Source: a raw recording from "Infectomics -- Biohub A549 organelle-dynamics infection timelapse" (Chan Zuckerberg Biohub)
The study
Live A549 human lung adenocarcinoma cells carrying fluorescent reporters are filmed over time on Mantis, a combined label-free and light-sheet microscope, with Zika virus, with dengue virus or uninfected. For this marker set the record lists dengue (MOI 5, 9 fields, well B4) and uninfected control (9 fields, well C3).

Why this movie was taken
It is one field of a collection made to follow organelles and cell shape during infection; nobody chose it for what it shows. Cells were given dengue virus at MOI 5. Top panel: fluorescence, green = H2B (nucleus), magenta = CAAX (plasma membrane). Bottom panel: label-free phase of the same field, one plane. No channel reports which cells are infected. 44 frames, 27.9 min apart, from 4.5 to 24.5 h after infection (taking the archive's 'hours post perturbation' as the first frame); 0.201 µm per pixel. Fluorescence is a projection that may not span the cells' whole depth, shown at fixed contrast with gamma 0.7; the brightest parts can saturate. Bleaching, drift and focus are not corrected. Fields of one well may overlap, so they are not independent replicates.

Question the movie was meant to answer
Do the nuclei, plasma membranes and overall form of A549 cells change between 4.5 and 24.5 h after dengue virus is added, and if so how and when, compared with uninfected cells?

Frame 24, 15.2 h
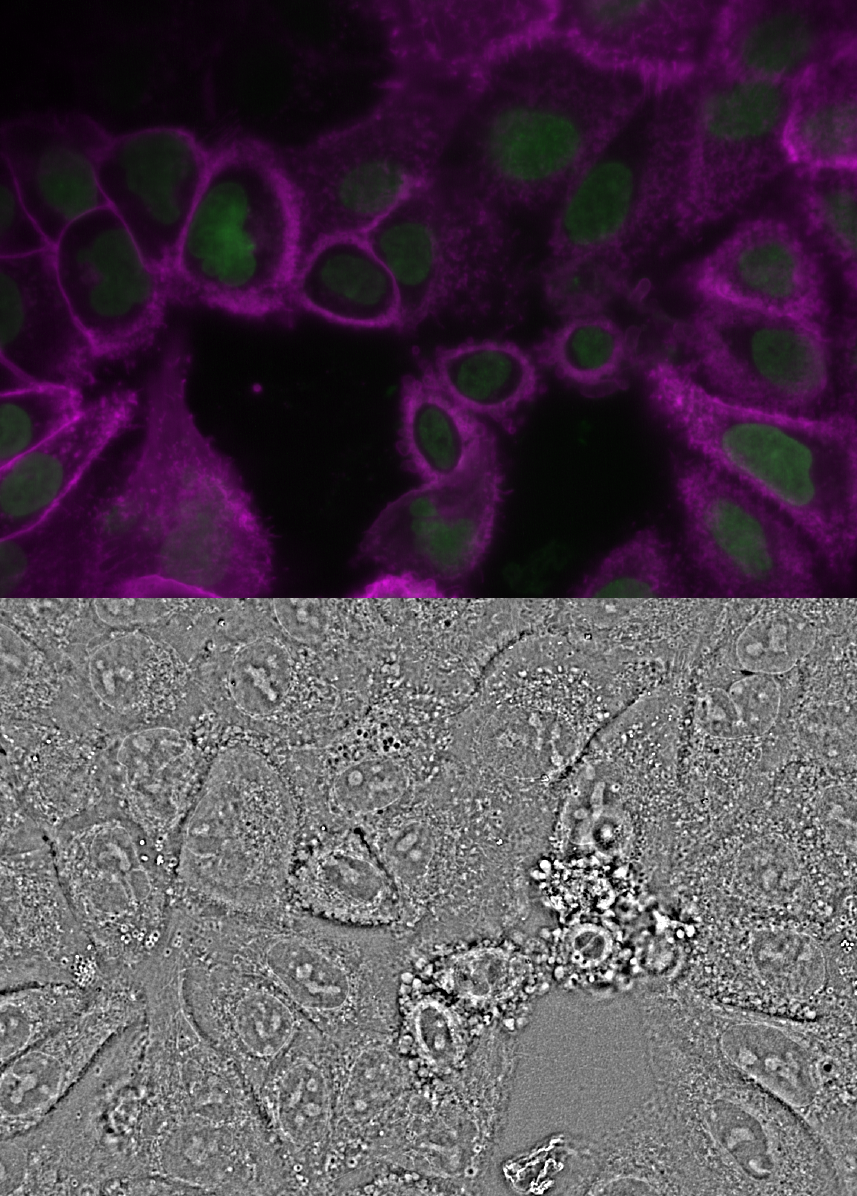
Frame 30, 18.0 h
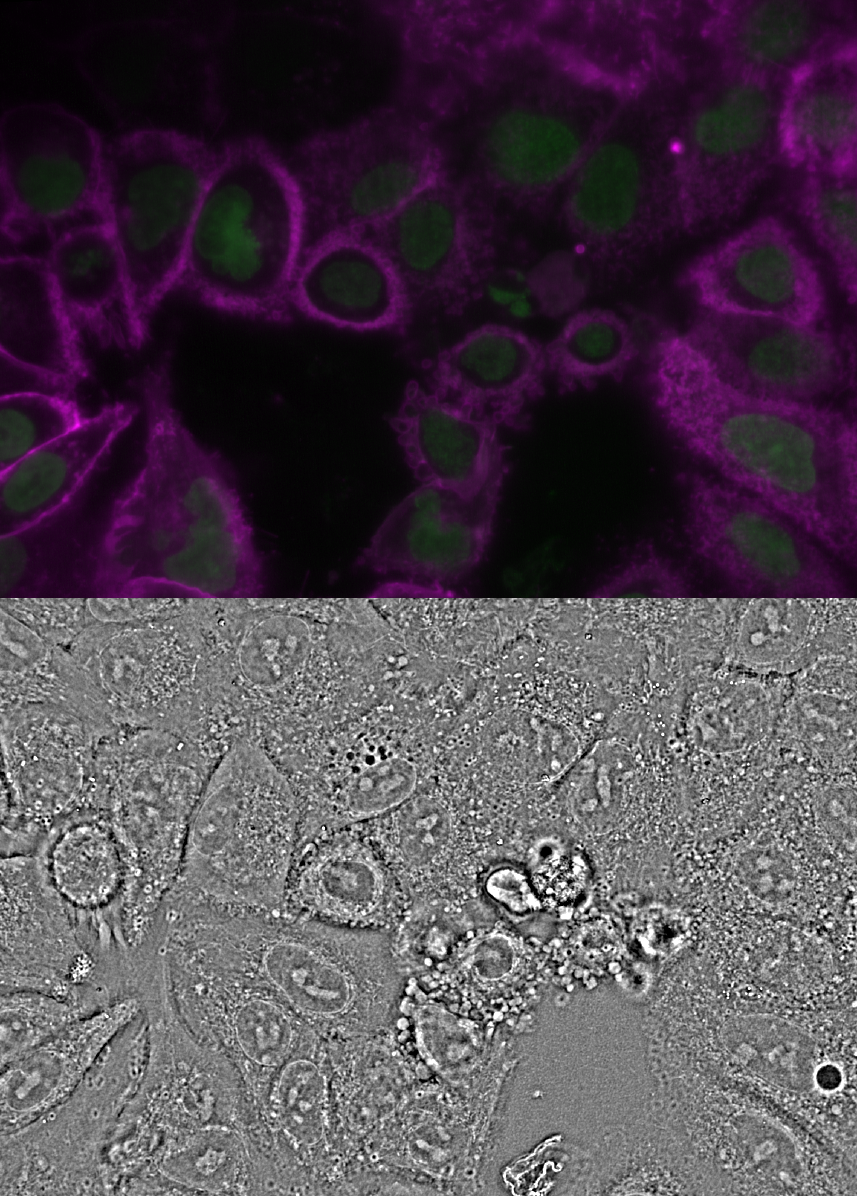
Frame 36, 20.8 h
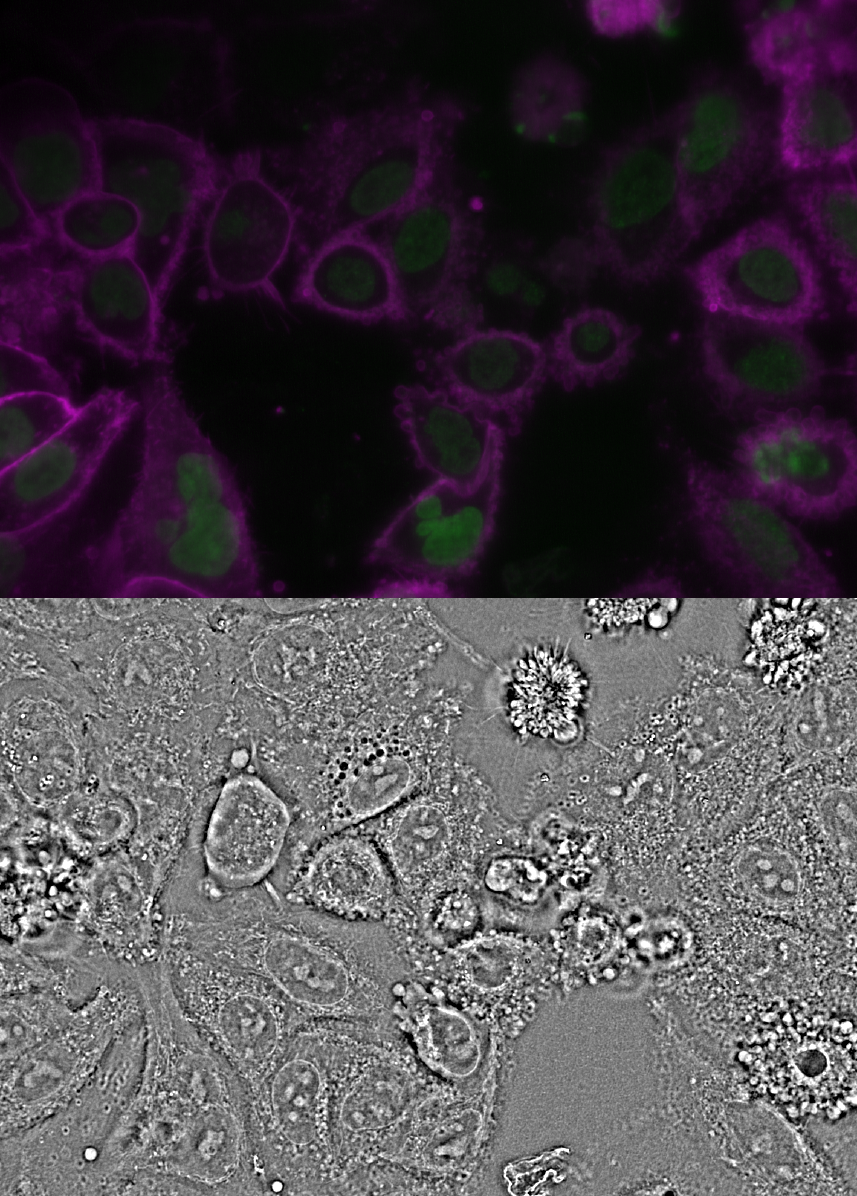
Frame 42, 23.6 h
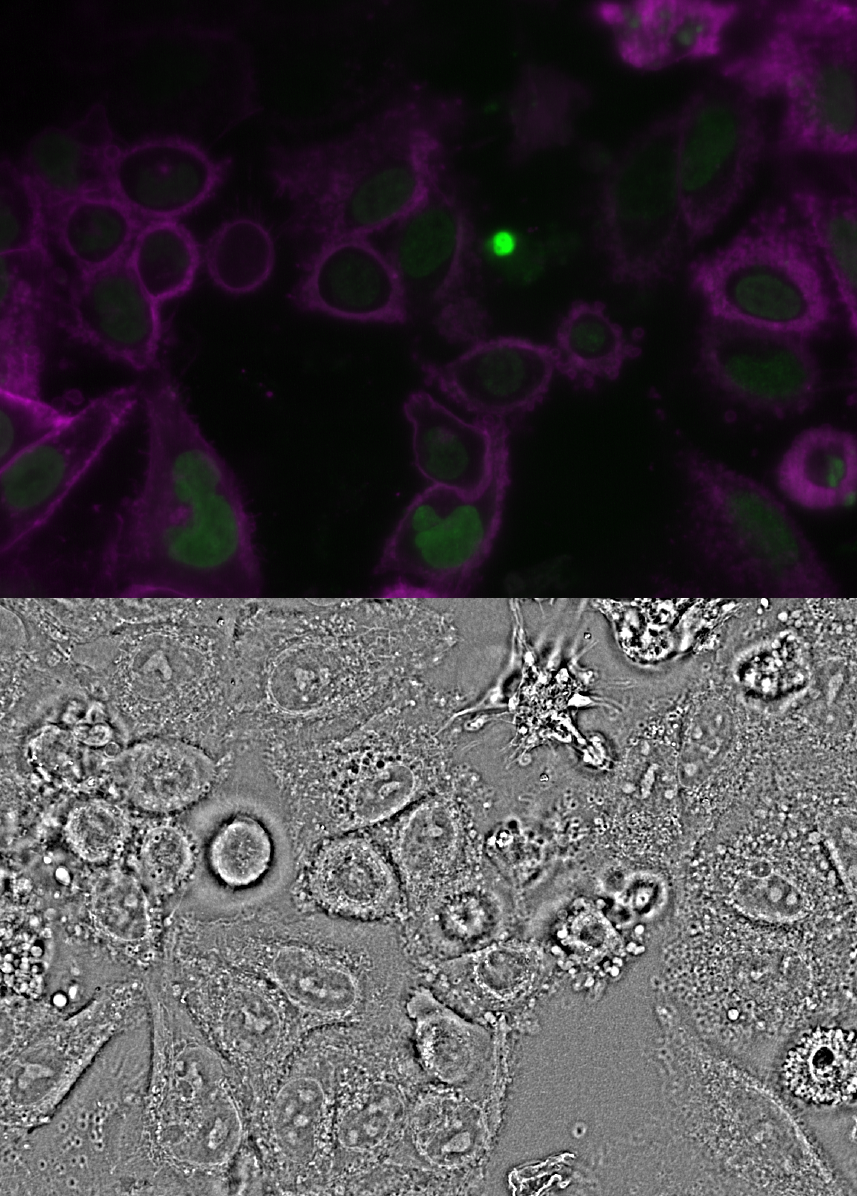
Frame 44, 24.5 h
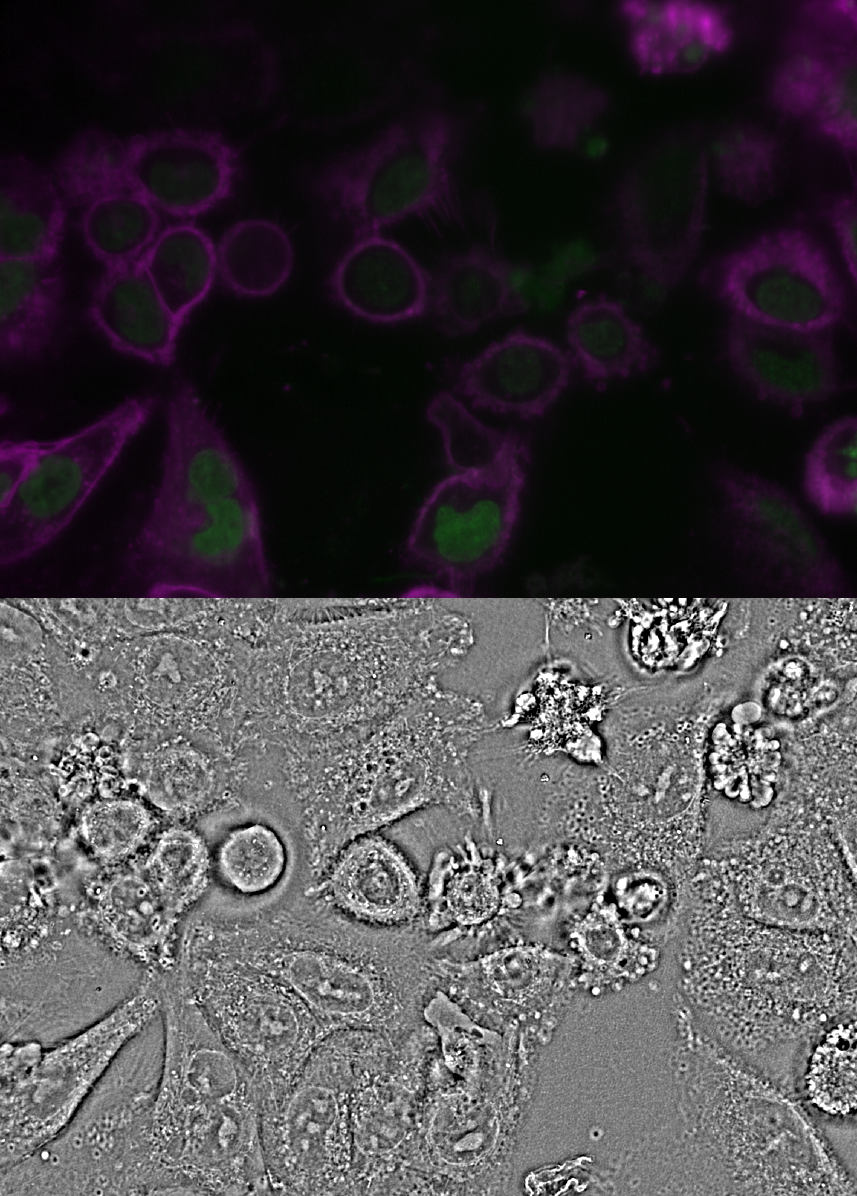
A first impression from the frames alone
A round dark body appears in phase over the large right-hand cell hours before its collapse, and the collapsed cell then has a hollow centre. Seen: a discrete dark disc with a bright rim is present in phase near this cell's nucleus from about 13.8-14.7 h. It is more conspicuous at 17.1-19.8 h and stays in nearly the same place through 20.3 h. By 20.8 h the cell has contracted into a blebbing sphere with a dark round core at about that position, and from 21.2-23.6 h CAAX forms a thick ring or crescent around an unlabelled hollow. The earlier notes do not mention it. Inference: it could be a large vacuole, a lipid droplet or engulfed corpse material that preceded death in this cell, making it a possible early visible sign. It could equally be a floating particle or a bubble in the light path. Apparent growth may be defocus.

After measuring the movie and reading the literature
Growing bubble inside a cell before it dies
A round, probably fluid-filled bubble beside the nucleus of one cell in a dengue-treated culture grew to nearly 7 micrometres before the cell rounded up and blebbed; similar bubbles grew in uninfected cells that stayed spread, so the bubble is not specific to dengue, though too few cells were seen to say whether it raises the risk of death in the dengue culture.

What could not be tested comes first: no channel says which cells are infected, only one phase plane is available, and there is no fluid or lysosome tracer. Nothing here shows what the body is made of or that it kills.

The dark disc is real and inside the cell. It becomes clear at 14.3 h, widens from about 1.4 to 6.8 µm by 19.4 h, and measures 5.5 µm in the last frame before collapse. While the cell moves several micrometres between frames 22 and 24, the disc goes with its nucleus (step correlations 0.82 and 0.88). The CAAX signal at the same spot falls to about half of its surroundings and the nucleus is dented there. Two independent channels agree, so a particle in the light path, the projection, or defocus alone does not account for it; defocus may explain the smaller size at frame 35. Dark phase and an empty interior suggest a watery vacuole; that is inference.

The 'hollow centre' after collapse is not simply the vacuole. The CAAX-free zone is 11.7 µm wide at frame 36, twice the disc, and 63-96% of it carries histone in frames 36-37. At frames 39-40 it is smaller and mostly free of histone, so a vacuole contribution is possible.

Is it an early sign of death? I followed each vacuole-bearing cell that the detector tracked. None of 7 uninfected cells collapsed, including one whose vacuole grew to 6.5 µm, but four of the 7 had only about 1.4-3.3 h of follow-up. In dengue fields 2 of 4 collapsed: the cell reported here and one in B4_002001 whose vacuole grew for about two hours and which was a blebbing ball in the next frame. Of the other two, one stayed spread as its vacuoles shrank; one lost its vacuole and later filled with many large ones. The difference, 2 of 4 against 0 of 7, gives p = 0.11 and is confounded, as dengue fields contain more collapsed material overall. In the main movie 3 of 3 other collapses that could be checked had no large disc beforehand. So the vacuole is not specific to the dengue well and is not needed for collapse; whether it goes with collapse in dengue-treated cells is open.

Growing phase-lucent vacuoles, including in A549, are known with drugs (PMC9267113, PMC3118192), and virus-linked vacuolation is known for Zika, dengue in blood cells and BK virus. The record does not mention any. I score this low: a real body of a known kind with a weak, untested link to death.

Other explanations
1) Vacuole growth associated with coming death in dengue-treated cells (infection stress, paraptosis- or methuosis-like): for, 2 of 4 dengue vacuole cells collapsed against 0 of 7 uninfected, and the main body grew fastest; against, p = 0.11, more death in the dengue fields overall, short control follow-up, 2 of 4 dengue cells did not collapse, and 3 of 3 other main-movie collapses whose cells I could see beforehand had no large disc. About 20%. 
2) Vacuole as mechanical or osmotic cause of this death: not testable here; about 5%. 
3) Lipid droplet: expected high index, the disc is dark where nucleoli are bright; no refractive index value. About 3%. 
4) Engulfed corpse or cell-in-cell: no CAAX rim or H2B content, and it grew from a dot. About 1-2%. 
5) Floating particle, bubble or optical flaw: moves with the nucleus, dents it, void in fluorescence. Under 1%. 
6) Defocus as the cause of growth: the fluorescence void deepens too; may explain frame 35 only.

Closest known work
Nearest: PMC9267113 (passages opened): Jaspine B causes phase-visible cytosolic vacuoles and methuosis in A549. Same: cell line, phase vacuoles, link to death; differs: drug-induced. 
PMC3118192 (passages opened): macropinosomes fuse into growing phase-lucent vacuoles, transient at low dose; differs: compound, glioblastoma cells, many vacuoles. 
PMC11581322 (passages opened): BK polyomavirus causes transient endo-/lysosomal vacuolation without increased lysis; mock cells have only small endosomes, unlike the controls here. 
PMC9555206 (passages opened): Zika vacuoles and paraptosis-like death in neural progenitors, 88% of infected cells; cites Monel 2017 (PMC5470047, not opened). 
PMC8121593 (passages opened): dengue raises vacuolated mononuclear blood cells to 82.5% against 24.1% mock. Same: dengue and some vacuolation in mock; differs: blood cells, fixed stain. 
PMC11496782 (passages opened): label-free phase imaging of Japanese encephalitis virus in Vero; passages read do not describe vacuole growth. 
Left as new: only the time course of single vacuoles in this data set, with no established link to dengue.

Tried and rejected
My first draft said vacuoles in other dengue fields swell, shrink or persist without collapse; following every tracked cell showed one of them collapsed, so I withdrew that and raised the rival. The Laplacian tracker lost the disc after frame 30 and was replaced by disc-plus-rim template matching, which finds the known disc (f26-35, NCC to 0.87) and control bodies (to 0.93). Total detection counts (34, 72, 63 dengue; 108, 41, 93 control) include other round detail, so I do not use them as rates. Hollow segmentation failed at f43-44 and is clipped at f37. Not run: blind vacuole count per cell, matched survival analysis, all nine fields per well; too few cases and possible field overlap. Cannot be run: infection status, height in the phase stack, dextran or LysoTracker.

